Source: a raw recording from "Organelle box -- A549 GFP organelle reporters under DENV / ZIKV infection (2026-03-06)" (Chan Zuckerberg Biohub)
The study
Live A549 human lung adenocarcinoma cells, each well carrying one GFP-tagged organelle marker, were imaged in 3D every 6 h on a spinning-disk confocal. There were four conditions: two uninfected replicate wells, one Dengue-virus-infected well and one Zika-virus-infected well. The collection allows organelles and cell state to be compared between infected and control cells.

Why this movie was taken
It is one of 17 uninfected control fields with this marker, from well A6; other fields come from control well B6, Dengue well C6 and Zika well D6. Left panel: GFP-tagged PEX3, a marker for peroxisomes, as a maximum projection that may not span the full cell depth (gamma 0.7, fixed contrast; the brightest parts can saturate). Right panel: label-free phase of the same field, one plane, reconstructed from brightfield. Scale 0.353 µm per pixel. There are only 4 frames, at 0, 6, 12 and 18 h after the first; cells can move, divide or detach unseen between them. Filming began a few hours after virus was added to the infected wells; this well received none. Bleaching, drift and focus are uncorrected. Fields of one well may overlap and are not independent replicates. The field was not chosen for what it shows and may be uneventful.

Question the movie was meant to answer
Without virus, do the amount, brightness and distribution of the PEX3 signal, and the number, shape and arrangement of the cells, change over 18 h, and if so how?

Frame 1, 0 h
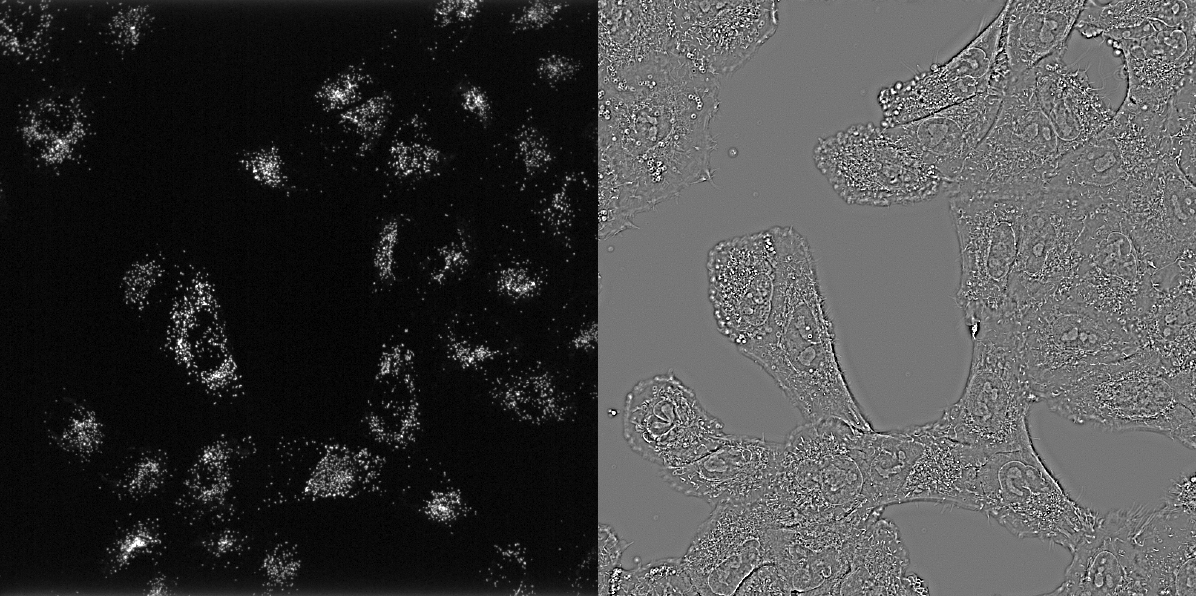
These A549 cells, a lung epithelial cancer line, are living as a spread, incomplete sheet, and their peroxisomes form numerous separate dots. Peroxisomes oxidise very-long-chain fatty acids, handle hydrogen peroxide, help make ether lipids, and host some antiviral signalling. PEX3 sits in their membrane and docks PEX19, which delivers new membrane proteins. Its GFP signal therefore reports where peroxisomal membrane is and how much tagged protein it carries, not the organelles' metabolic activity. In mammalian cells generally, peroxisomes ride microtubules, multiply by growth and division, and are removed by pexophagy. Without virus, this well tests how far that balance drifts through growth and crowding alone.

At the start, most peroxisomes gather close to the nucleus, often as a cluster on one side of it, with fewer scattered toward the cell edge. In the elongated cell bordering the large gap they instead ring a sparsely labelled nuclear region; the few dots within it probably lie above or below the nucleus in this projection. Its granular neighbour shows less than a third as many detectable dots, each about a quarter fainter, so the two touching cells differ perhaps in peroxisome number, expression or depth. Phase shows intact nuclei and nucleoli in a mostly flattened sheet, but several cells on the gap's margin, including this neighbour, look thicker, with refractile beads around their rim, as if not yet fully spread. About 30% of the field is still open space they could spread into. I see no clear mitotic rounding or widespread detachment.

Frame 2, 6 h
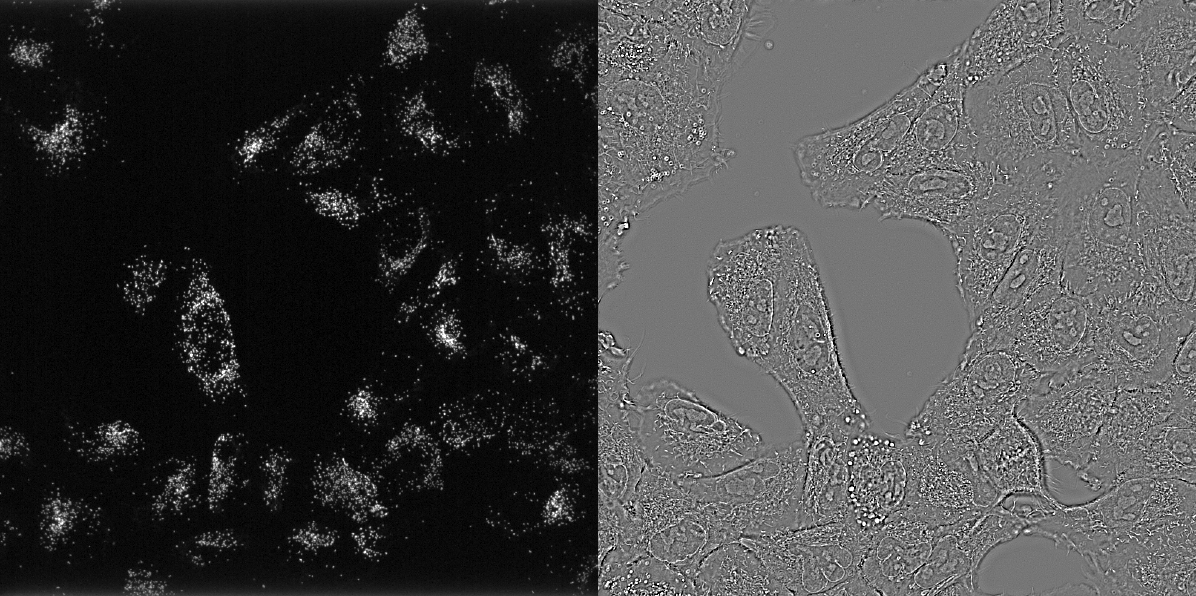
Over these 6 h the epithelial sheet reshapes itself mainly by cell spreading and migration, and open space falls from roughly 30% to 20% of the field. Beaded, thick cells of the upper projection flatten into a broad wedge that edges into the gap, and the compact cell at the far end of the lower sheet stretches out with its nucleus clearly visible. Actin-driven protrusion probably powers this.

The sheet is also proliferating. Beside the shrinking opening in the lower sheet, one thickened cell shows no nuclear outline but a short, dense bar across its middle, which is most likely a metaphase chromosome plate. Its peroxisomes are kept out of the centre and lie mostly in two groups on either side of the bar, joined along one margin. In HEK293 and HeLa cells peroxisomes gather at the spindle poles (PMC2633614); this arrangement is compatible with that, though no spindle is labelled here.

Elsewhere peroxisomes remain discrete dots and follow the new cell shapes. In the wedge they trail along a cell's long axis, while the large cell across the gap holds many in a crescent beside its sparsely labelled nucleus. Microtubule transport and displacement by the nucleus could both contribute. The elongated cell barely moves and keeps its perinuclear ring, so rearrangement elsewhere is not simply stage drift. Its granular neighbour loses some of its coarse phase texture, mainly the bright beads, while its peroxisomes persist in similar number. PEX3 dot brightness shows no field-wide rise or loss.

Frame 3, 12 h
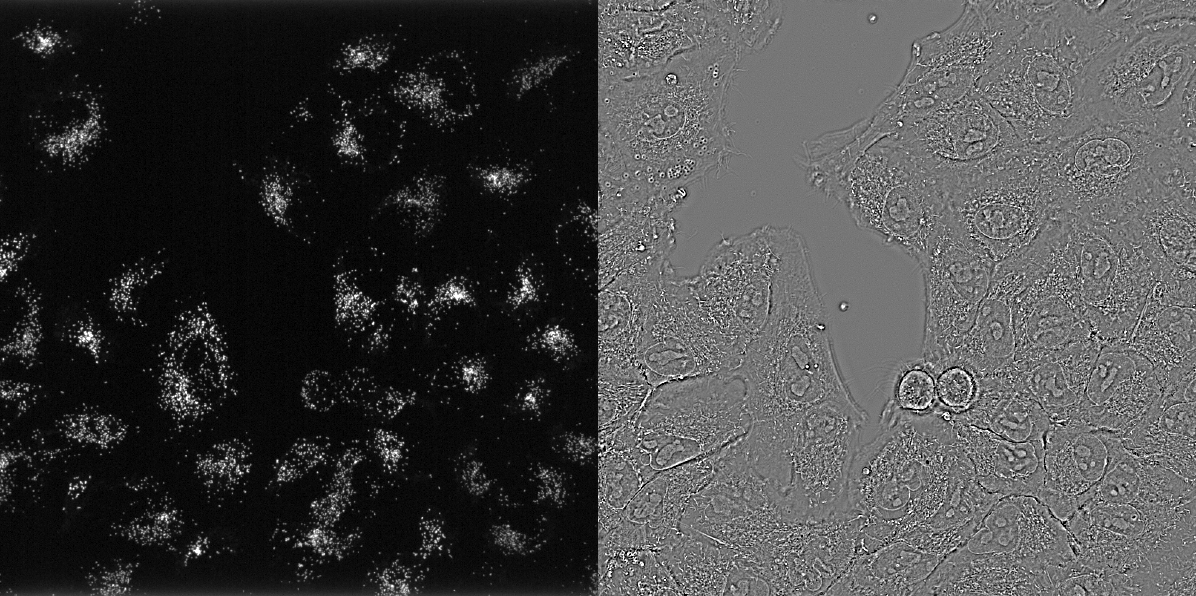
The sheet keeps growing by division as well as spreading. Two rounded, touching cells at the lower edge of the gap are almost certainly sisters finishing mitosis. Both carry peroxisomes: in one the dots encircle an empty centre, probably the chromatin or re-forming nucleus, while in the other they are fainter and scattered. The organelles have therefore been shared between the sisters, but rounded cells may extend beyond the projection, so the dots cannot show whether the split was equal. Near where the plate-bearing cell stood 6 h ago, two close nuclei now lie on either side of a straight cell border, each with its own peroxisome cluster. They may be its daughters, although nothing tracks them.

Elsewhere, cells fill the space on the far side of the elongated cell, the opposite border advances, and the small openings in the lower sheet close, leaving little more than a tenth of the field open. More PEX3 clusters occupy the field, fitting more cells in view through division and migration. Many interphase cells hold peroxisomes compactly beside the nucleus, probably gathered along microtubules near the centrosome. In the elongated cell the nucleus has slid about 14 µm back from the cell's tip while the tip itself stayed in place, and the peroxisome ring has gone with it. This suggests that the peroxisomes are held to the nucleus or its microtubule array rather than fixed in the cell. Dot brightness stays broadly similar, so the added signal mostly reflects more cells.

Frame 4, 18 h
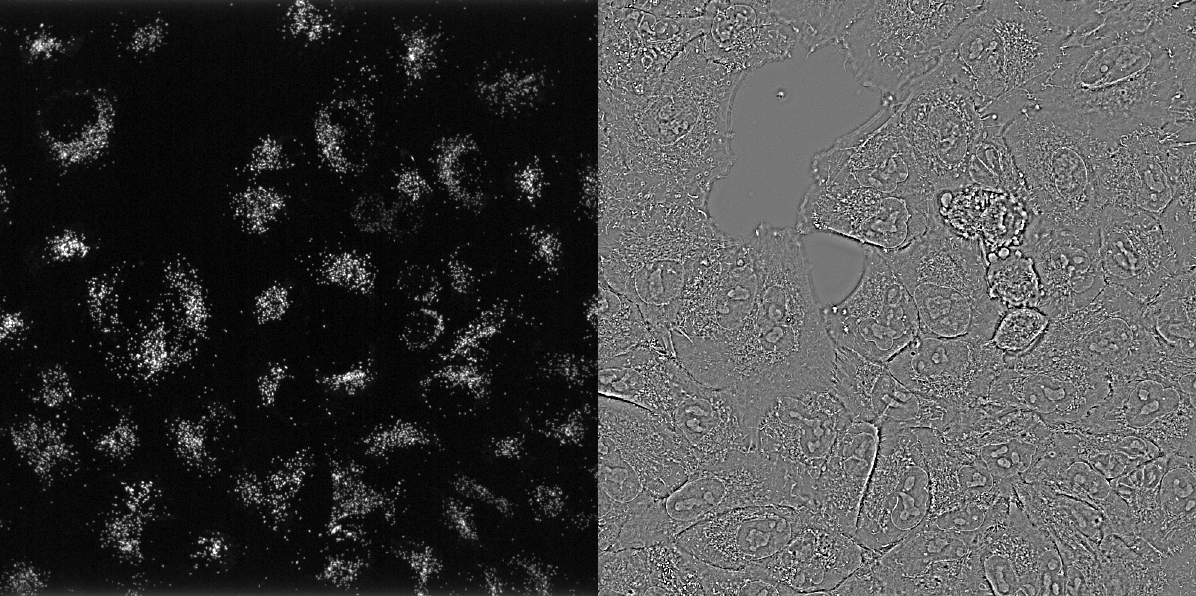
The sheet is close to sealing its gap: cells from opposite sides have met, leaving a smaller main opening and a small enclosed remnant, together about 5% of the field. Migration probably did most of this, helped by proliferation. The rounded sisters have left their earlier site, where flattened cells now lie, so they may have respread or moved.

Inside the sheet, a row of rounded, lumpy cells has appeared. The uppermost body has two lobes, each with its own dim ring of fine PEX3 dots, so it is probably two touching cells. Blebs stud its rim and the next cell's. Blebs form in cytokinesis and in spreading as well as in apoptosis (PMC6391022), so this could be a pair finishing division or dying cells; the faint dots may only be out of the projection's depth. The lower two press together, with their brightest peroxisomes near the shared border, and could be another sister pair, but identity cannot be traced across 6 h.

The elongated cell's nucleus has moved again, by roughly 19 µm back toward the tip, and its peroxisomes have followed, now lying mainly along one side and below it. Beside the adjoining nucleus, the granular neighbour's own crescent completes what looks like one horseshoe, so the pattern is best read as two cells' peroxisomes side by side. That neighbour's dots have become brighter as it spread, which fits peroxisomes coming into the imaged depth, though more tagged protein is possible. Elsewhere most peroxisomes stay perinuclear dots of similar brightness. Without virus, then, PEX3 signal rises in step with the area cells cover, with no peroxisome loss or clumping across the field.

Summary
Without virus, A549 cells close an incomplete sheet while each cell keeps a population of discrete peroxisomes. PEX3, in the peroxisome membrane, helps bring in new membrane proteins; microtubule transport and peroxisome growth, division and pexophagy probably set where and how many there are. At 0 h thick, beaded cells and flatter ones border wide gaps, with most peroxisomes beside or around the nucleus. By 6 h the upper cells have spread into a wedge, peroxisomes follow their lengthened shapes, and one cell with a probable metaphase plate keeps its peroxisomes out of the cell centre. At 12 h two rounded sisters finishing division both carry peroxisomes, showing inheritance by both but not an equal split. By 18 h cells from opposite sides meet, leaving a smaller opening and an enclosed remnant. Migration, spreading and proliferation probably close the gap together, though their shares are unknown. A row of rounded, partly blebbed cells at 18 h, the uppermost with two dim peroxisome rings, could be late-dividing pairs or dying cells. Other peroxisomes remain mostly perinuclear dots.

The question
Largely answered for this field. Between 0 and 18 h, open space falls from about 30% to 5%, PEX3 clusters (a rough stand-in for cells) rise from about 35 to 46, and total PEX3 signal rises by about a third. Signal per cell-covered area changes by only about 5%, and median dot brightness by about 5%, so the added signal mostly follows the spreading, growing sheet. Three other control fields, one from this well and two from the second, also lose open space and keep signal per covered area within a few per cent from first to last frame. Distribution changes locally with cell shape, nuclear movement and division, but dots keep the same spacing and stay mostly perinuclear, without general loss or clumping. The cells become more crowded and continuous. Uneven labelling, saturation of a few per cent of dots, uncorrected bleaching and focus could hide modest shifts. Four frames cannot give division rates or peroxisomes per cell, and the fields are not independent replicates.

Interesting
1. The elongated cell's nucleus slides about 14 µm back from a stationary tip by 12 h, then about 19 µm toward it by 18 h, and its peroxisomes travel with it. The apparent horseshoe at 18 h is these peroxisomes beside the neighbour's own crescent, so cell fusion is not needed to explain it. The nucleus and centrosomal microtubules may carry the peroxisomes together. Confidence is high for the movement, low for the cause. Microtubule and centrosome labels, with brief nocodazole treatment and imaging every few minutes, would test it.

2. The large cell across the gap holds a ring at 0 h, then a crescent beside its nucleus from 6 to 18 h. This could reflect lasting centrosome-directed polarity or nuclear displacement. Confidence is moderate for the pattern, assuming it is the same cell, and low for the cause. The same centrosome and microtubule labelling would test it.

3. The granular cell beside the elongated one loses some coarse phase texture by 6 h, and its PEX3 dots brighten by about half over 18 h in similar number, while the elongated cell's do not. Flattening into the imaged depth explains both most simply; rising expression, or loss of lipid droplets for the texture, remain possible. Confidence is moderate for the change, low for the cause. Full-depth stacks with a cell-height measure and a lipid-droplet dye would separate these.

